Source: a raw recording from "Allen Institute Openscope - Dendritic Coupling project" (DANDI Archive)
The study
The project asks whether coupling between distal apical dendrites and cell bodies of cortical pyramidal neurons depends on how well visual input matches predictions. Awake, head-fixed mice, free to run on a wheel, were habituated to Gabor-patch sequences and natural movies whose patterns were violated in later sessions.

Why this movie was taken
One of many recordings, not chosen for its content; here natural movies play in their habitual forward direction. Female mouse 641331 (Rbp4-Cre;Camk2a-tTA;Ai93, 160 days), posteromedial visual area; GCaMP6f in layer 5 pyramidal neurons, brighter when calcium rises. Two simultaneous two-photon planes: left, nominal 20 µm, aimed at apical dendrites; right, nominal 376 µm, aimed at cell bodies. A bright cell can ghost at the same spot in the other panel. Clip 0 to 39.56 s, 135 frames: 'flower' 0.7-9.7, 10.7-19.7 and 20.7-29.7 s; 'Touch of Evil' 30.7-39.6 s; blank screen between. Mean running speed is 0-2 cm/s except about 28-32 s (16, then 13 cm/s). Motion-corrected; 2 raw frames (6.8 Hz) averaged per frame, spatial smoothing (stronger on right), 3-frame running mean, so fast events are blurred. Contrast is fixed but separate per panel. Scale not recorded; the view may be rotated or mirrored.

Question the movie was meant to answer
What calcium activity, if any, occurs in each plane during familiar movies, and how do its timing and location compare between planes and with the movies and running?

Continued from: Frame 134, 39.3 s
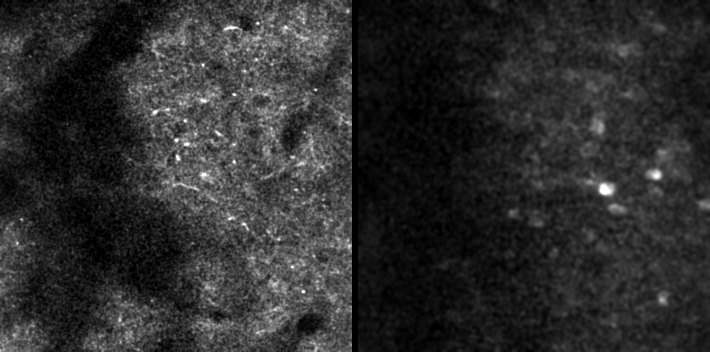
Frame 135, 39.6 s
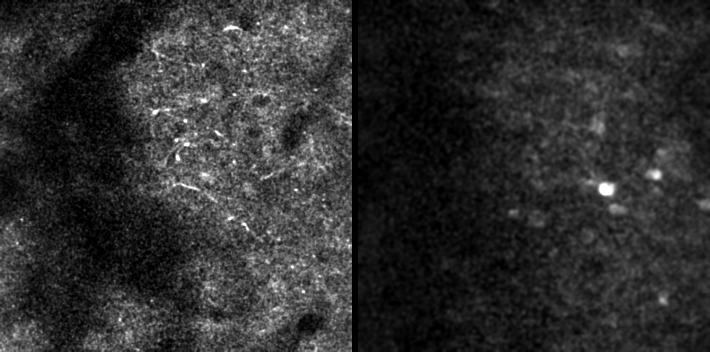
The layer 5 neuron that burst at 39.3 s keeps its calcium high as "Touch of Evil" ends, and superficial processes scattered across the field strengthen with it. Its soma remains the brightest in the deep plane and is slightly stronger, while several neighbours dim a little, so continued or very recent spiking is likely.

Beside the broad vessel, a thin process becomes continuous over a greater length and a faint curved one sharpens. Across mid-field a straight process gains contrast, and the upper branched process fills in. The straight process begins near the soma's ghost position, but its narrow, elongated shape suggests a dendrite or axon. Back-propagating spikes or shared layer 1 input fit, although three-frame averaging hides whether soma or processes rose first.

The long-standing bright points hold their places, favouring calcium over drift; this last frame is grainier, probably because fewer raw frames enter its average, so small losses of contrast mean little. The clip ends before any decay. The match is striking, but because this soma's earlier burst came without these branches, it remains suggestive rather than proven.

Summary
Layer 5 pyramidal neurons receive local and feedforward input near their somata and feedback on tufts in layer 1. GCaMP6f reports calcium entering either compartment through back-propagating spikes or, in tufts, dendritic spikes. Here activity was sparse and staggered: an edge soma was active at about 1.8-3.8 s, a diffuse soma near 3.5, 7.5 and 18.0 s, the elongated soma from 22.1 s, one near the vessel shadow at 25.1-27 s, the steadily bright soma from 28.3 s and another in the blank at 30.4 s. One compact soma rose repeatedly, at 3.0-3.5, 20.1-20.7, 26.6 and 39.3-39.6 s. Superficial processes, probably mostly tuft branches with perhaps some axons, produced brief events throughout, and some sets of branches recurred. The widest activation, at 29.2-29.8 s, came during running and reused branches already seen while the mouse was still; fixed bright points stayed in place, so it is probably calcium rather than a focus shift. Activity continued across movies, blanks and rest.

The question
This movie answers the question partly. Both planes are clearly active, and their coupling looks selective. Two recurring sets each rose with the same soma both times: processes across the broad vessel with a dim soma in the vessel shadow (4.7-5.3 and 25.1-25.7 s), and the branched process beside the small gap with a soma lower in the field (19.2-19.8 and 28.6-29.5 s). Neither match arose by chance in 120 time-shifted comparisons. Weaker candidates occur at 3.5-4.1 with 29.2-30.1 s, and at 27.2 with 29.5 s. Other superficial events, at 6.5, 14.5 and 31.6 s, had no clear somatic burst. In mouse V1 nearly all tuft events also appear in the soma (PMC6974354), so out-of-view parents or axons are likely there. Branches cannot be traced, and temporal averaging hides order. Movie locking is not shown: the edge soma's burst did not recur, the late upper-soma events were different cells, and the far-side processes came 4.0 and 4.4 s into two flower passes but not the other. Around running, one strong somatic burst, a few modest ones and a diffuse rise in both planes occurred, but one bout and one "Touch of Evil" pass settle neither influence.

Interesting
First, one soma stays bright almost throughout, yet brightens further at 28.3-28.9 s. High resting calcium or indicator expression, plus real spiking, could explain this. I am fairly confident in the pattern, not its cause. Paired electrical recording, or imaging with a calcium-insensitive reference protein, could separate them.

Second, the compact soma burst strongly at 20.4 and 39.3 s, but the many branches active at 39.3 s stayed almost dark at 20.4 s. Either larger bursts invade the tuft more fully or the branches belong to other cells driven by shared input. Confidence in the pattern is high, in either cause low. Sparse labelling and faster imaging of traced branches with their soma would test this.

Third, processes beside the broad vessel dimmed by 26.0-26.3 s while the nearby soma stayed bright until 26.3 s, and the paired processes of 32.5 s likewise faded before a dim soma. Thin dendrites may clear calcium faster, or the parents may differ. Confidence is moderate for the timing and low for the cause. Faster unaveraged imaging over many repeats would decide it.

